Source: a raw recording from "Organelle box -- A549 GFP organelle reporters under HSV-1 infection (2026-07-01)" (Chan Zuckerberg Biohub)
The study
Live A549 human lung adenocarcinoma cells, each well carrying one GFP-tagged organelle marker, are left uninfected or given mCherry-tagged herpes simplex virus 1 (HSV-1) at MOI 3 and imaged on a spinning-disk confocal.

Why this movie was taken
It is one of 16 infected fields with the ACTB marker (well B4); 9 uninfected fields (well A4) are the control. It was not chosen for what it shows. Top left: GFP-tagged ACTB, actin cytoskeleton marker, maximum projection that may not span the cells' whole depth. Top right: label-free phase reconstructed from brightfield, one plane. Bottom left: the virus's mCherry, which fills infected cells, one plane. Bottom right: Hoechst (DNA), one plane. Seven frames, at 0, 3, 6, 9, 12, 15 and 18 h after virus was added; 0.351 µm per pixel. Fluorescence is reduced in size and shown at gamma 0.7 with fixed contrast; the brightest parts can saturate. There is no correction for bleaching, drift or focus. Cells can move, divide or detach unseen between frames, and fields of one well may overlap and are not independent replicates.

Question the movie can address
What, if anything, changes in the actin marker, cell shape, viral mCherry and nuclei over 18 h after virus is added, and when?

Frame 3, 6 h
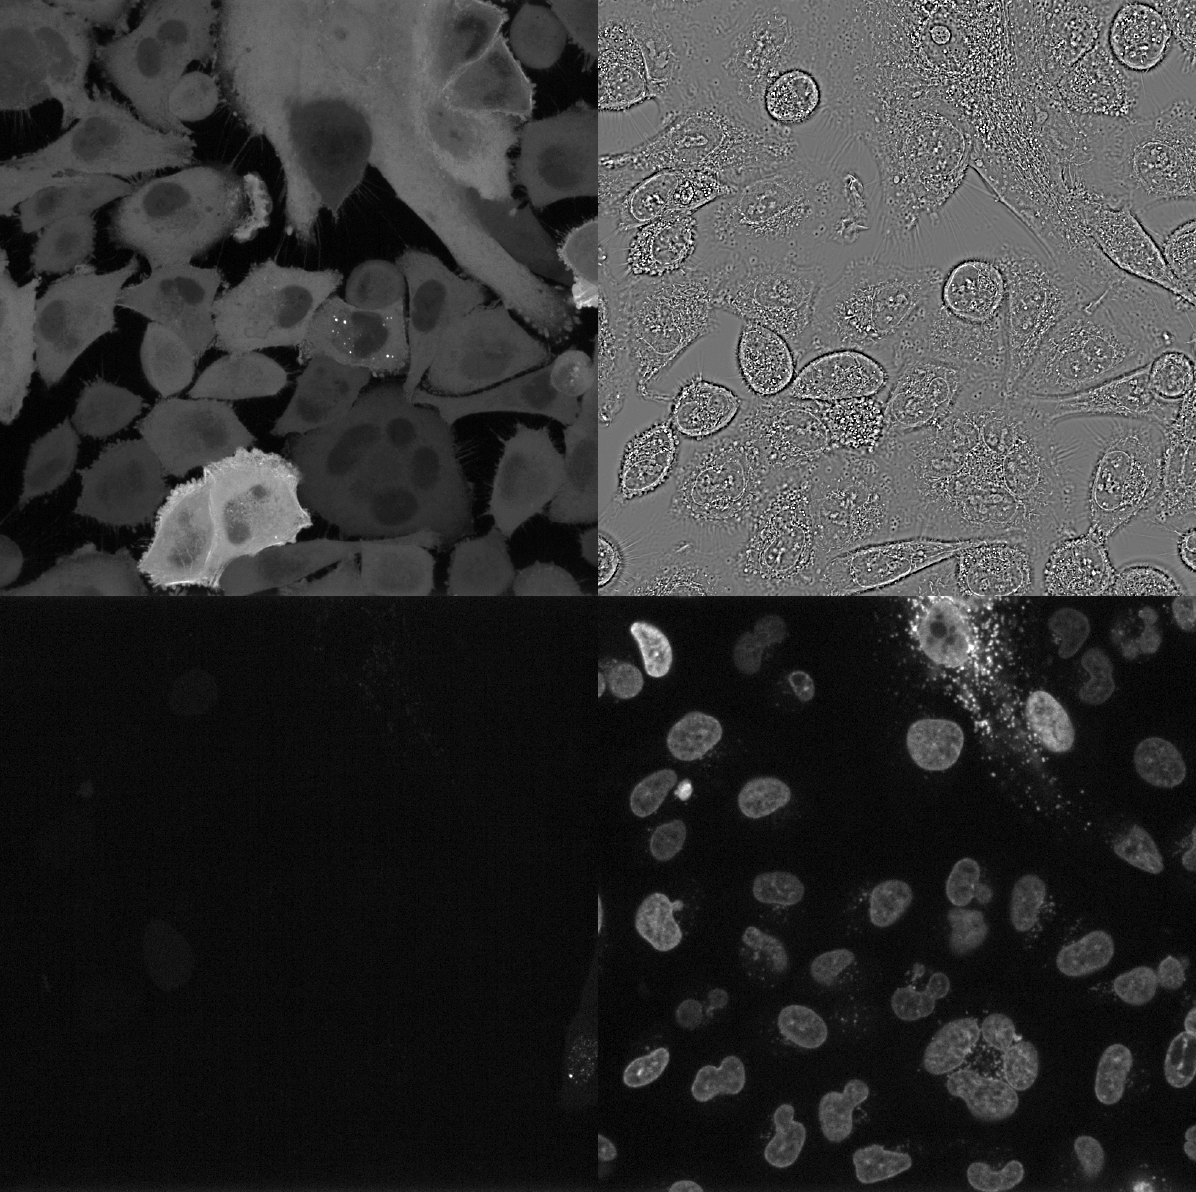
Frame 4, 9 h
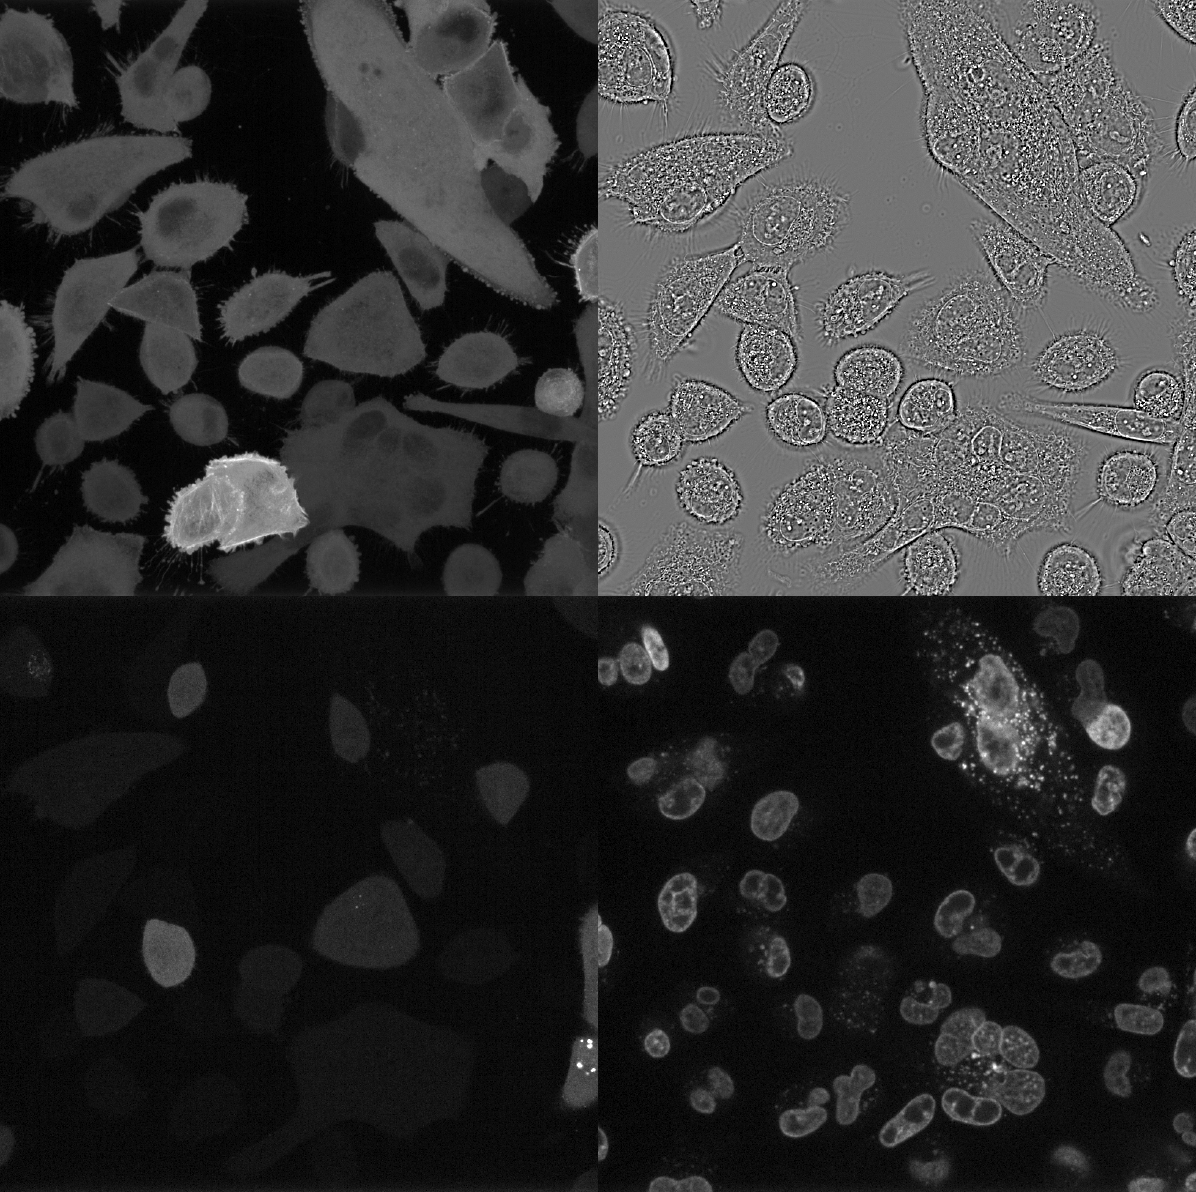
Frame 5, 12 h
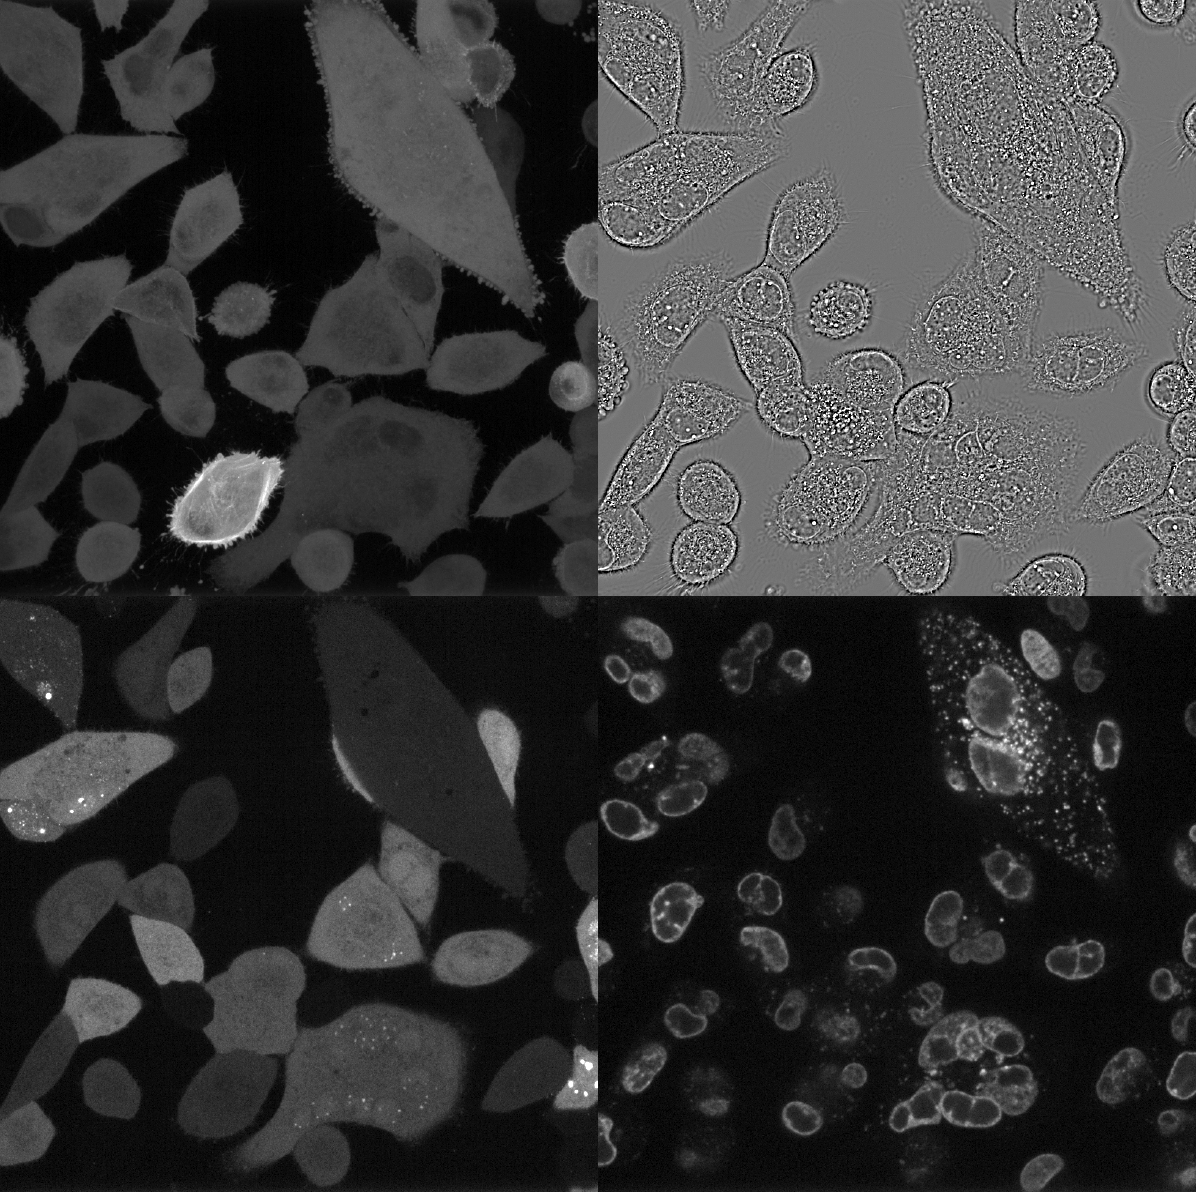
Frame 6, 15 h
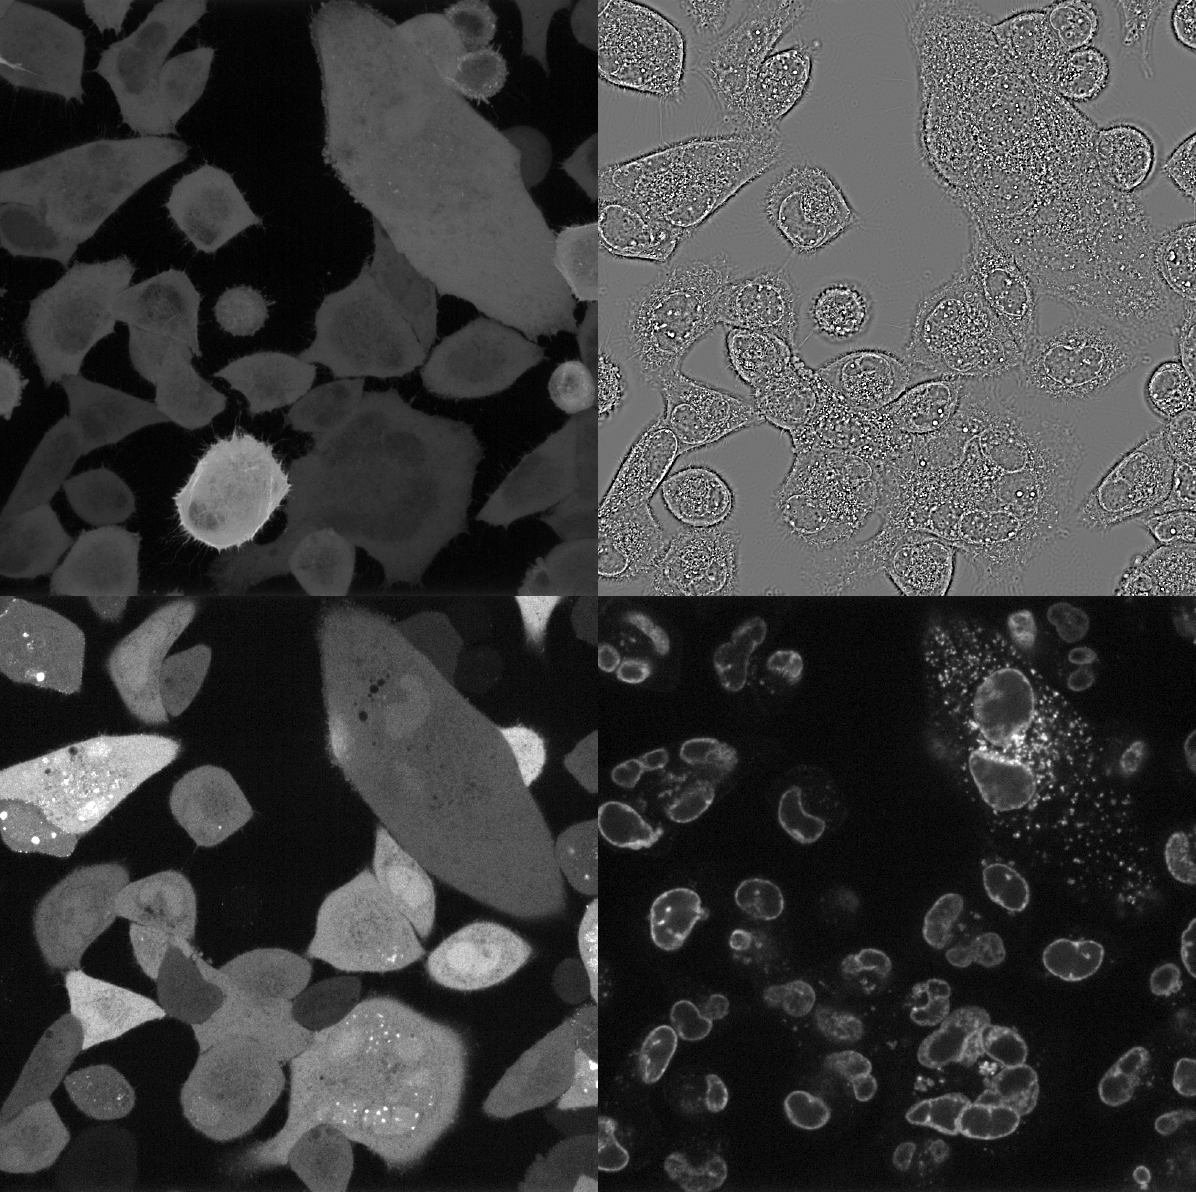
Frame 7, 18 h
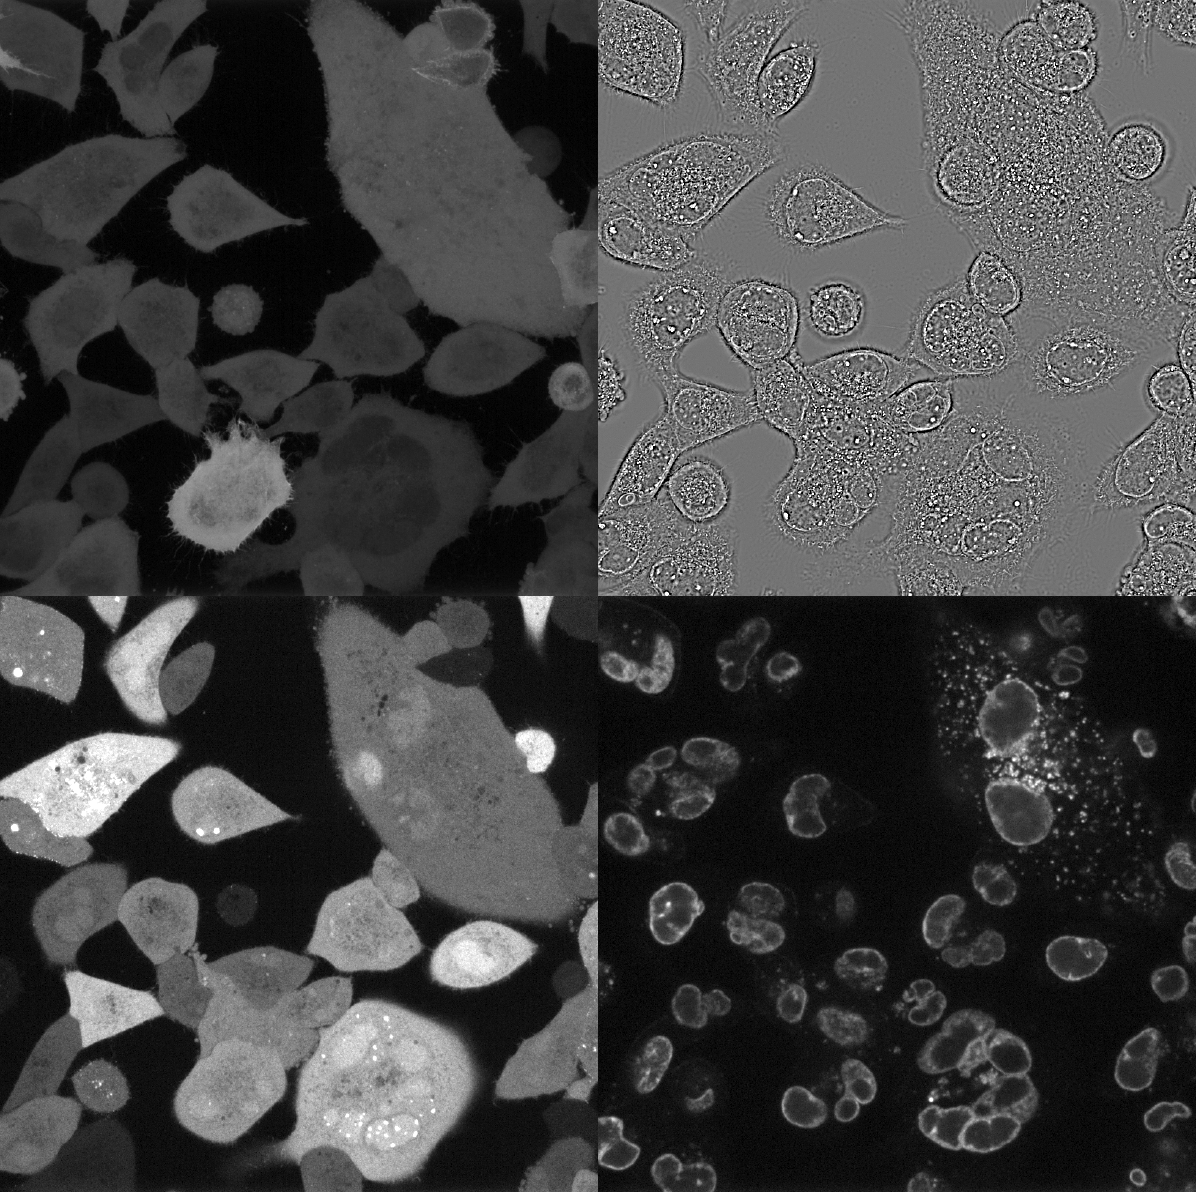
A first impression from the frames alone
A small, brightly infected cell flattens against the giant cell and a bright body later lies inside the giant cell's outline. At 9 h a separate mCherry-positive oval sits at the giant cell's left edge, close to where a GFP-poor cell lay at 6 h. At 12 h a thin, very bright mCherry crescent hugs the giant cell's margin at almost the same place. At 15 h it is a brighter patch at the edge, and at 18 h a compact bright oval lies within the giant cell's outline. The oval sits between the two large Hoechst-rimmed nuclei and does not clearly match either. The notes do not mention it. A small infected cell may be slipping under, being engulfed by (cell-in-cell), or fusing with a giant neighbour that fills steeply with mCherry over the same interval. Plain overlap in one optical plane is the leading mundane explanation, and identity across 3 h gaps is inferred.

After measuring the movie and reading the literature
Spreading giant cell overlaps a rounded infected neighbour
In one herpes-infected field, one small infected cell comes to lie within the outline of a giant spreading neighbour while keeping its own brighter viral fluorescence, which fits overlap better than fusion, although swallowing by the giant cell cannot be excluded without depth images.

The test that would decide this, a z-stack placing the small cell above, below or inside the giant, cannot be run on these files. GFP is a maximum projection and the other channels are single planes, so projection by itself can make a neighbour look as if it is inside.

The described sequence is in the pixels, once. At 6 h a GFP-poor cell with its own nucleus sits at the giant's left edge. At 9 h it is an mCherry-positive oval of about 335 µm², with a separate nucleus. At 12 h it is a crescent on the margin, with a small nucleus apart from the giant's two; at 15 h a soft patch with a blurred Hoechst glow; at 18 h an oval matching neither giant nucleus. Overlap with the giant's GFP mask rises from 28% to 79% to about 100%. Identity across 3 h gaps is inferred.

At 18 h phase shows a round outline of about 20-22 µm, larger than the mCherry oval, and no nucleus is in plane. The slice probably cuts only part of a rounded cell lying at a different height from the giant's nuclei.

Fusion by 18 h is poorly supported. The small cell stays 2.2 times brighter, and its rises (5.67-, 1.33- and 1.36-fold) resemble those of one unfused neighbour (5.26, 1.40, 1.29). Contrast with the giant falls from 5.5 to 2.2 after 12 h, which could suggest exchange, but that neighbour's contrast falls alike, from 7.5 to 3.0. Fusion is described as rare in HSV-1 infection without a syncytial mutation or drug.

Overlap is preferred over engulfment. The giant grows from 4,461 to 6,556 µm² by GFP between 12 and 18 h and partly covers a second rounded cell. Overlapping or abutting cells with distinct mCherry levels were seen in 3 of 3 other infected fields from the same well. A wholly enclosed bright body was found in 0 of 3, by a detector that finds this one only at 18 h. No vacuole gap or crescent host nucleus is visible, though early entosis can lack a gap.

One measurement leans the other way: in the 18 h mCherry plane, giant-like signal borders the oval in 7 of 8 sectors and surrounds its bright core. In the eighth the oval's shoulder opens to the free edge. This fits blur, indentation or partial engulfment, so engulfment keeps about 15%.

Late rounding in HSV-1 infection is known (PMC7948757). The record has no paper and does not mention this event. Whether infection causes the overlap is untested, because the uninfected fields lack the mCherry needed to look for it.

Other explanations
1. Cell-in-cell engulfment (about 15%).
For: inside the giant's outline at 15-18 h; round; core enclosed in one plane.
Against: no dark vacuole gap, no crescent-shaped host nucleus, and an opening at the free edge. Early entosis can show close membrane apposition without a visible gap (PMC5624876), so this is not excluded.

2. Fusion or cytoplasmic continuity by 18 h (about 3%).
Against: a soluble mCherry should equalise quickly (established knowledge; mobility not tested here), yet the small cell is 2.2 times brighter at 18 h. Its rises (x5.67, 1.33, 1.36) resemble one unfused neighbour (x5.26, 1.40, 1.29). Sharing 0.33 over about 335 of 5,000 µm² gives about 0.02, ignoring thickness, against the giant's 0.27.
Ambiguous: the falling contrast, but the neighbour shows it too. A narrow or late connection is untested.

3. A nuclear lobe or inclusion of the giant (about 1%).
Against: matches neither nucleus; separate phase ring.

4. Drift, saturation or misregistration creating the body (below 1%).
Against: GFP and mCherry edges agree at the one usable row; saturation low. Projection is a different matter: it creates the appearance of being inside, and is the main explanation above.

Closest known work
Nearest: PMC7948757 (opened at passages), live staging of HSV-1 infection. Same: infected cells round up late, with blebs and thin protrusions. Differs: no small cell overlapped by a giant neighbour in the passages read. Left as new: only one example of such an overlap.
- PMC5624876 (opened at passages): entosis in adherent A431 and MCF7 cells, 1.5-2% of cells. Same: round inner cell with a flat outer cell. Differs: uninfected; enclosure shown by microscopy including SEM; vacuole and crescent host nucleus not seen here.
- PMC12524069 (opened at passages): two-colour dye entosis assay, the kind of test missing here.
- PMC5962101 (opened at passages): cell fusion rarely occurs in HSV-1 infections; syncytia with Syn mutants or salubrinal. The strain here is not stated.
- PMC6249643 (abstract opening only): label-free imaging of virus-induced cell changes including HSV.
- Searches on cell-in-cell with HSV, other viruses or A549, and on infected-cell extrusion gave no HSV-1 match; a limited search.

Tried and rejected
- Compact-body detector on four infected movies, 12-18 h: found the main object at 18 h only, plus two main-movie hits at the frame edge, (588,478) and (585,586), judged to be slices of cells cut by the frame. No hits in the other three. It misses dim-in-bright overlaps, so its zero is weak.
- First giant-area estimate (4,584 to 7,093 µm²) could include brighter neighbours; replaced by a check. The area at 9 h (4,363 µm²) includes part of a neighbour and is not used; the mCherry mask failed at 9 h.
- Edge sharpness as a focus measure: method-dependent (4.6 vs 10.5 µm at 15 h), so not relied on.
- Automatic phase-ring fit gave 22.5 µm at (372,172), slightly off the ring seen by eye.
- GFP edge at row 220 was spurious.
- Depth order from maximum-projected GFP: not recoverable.

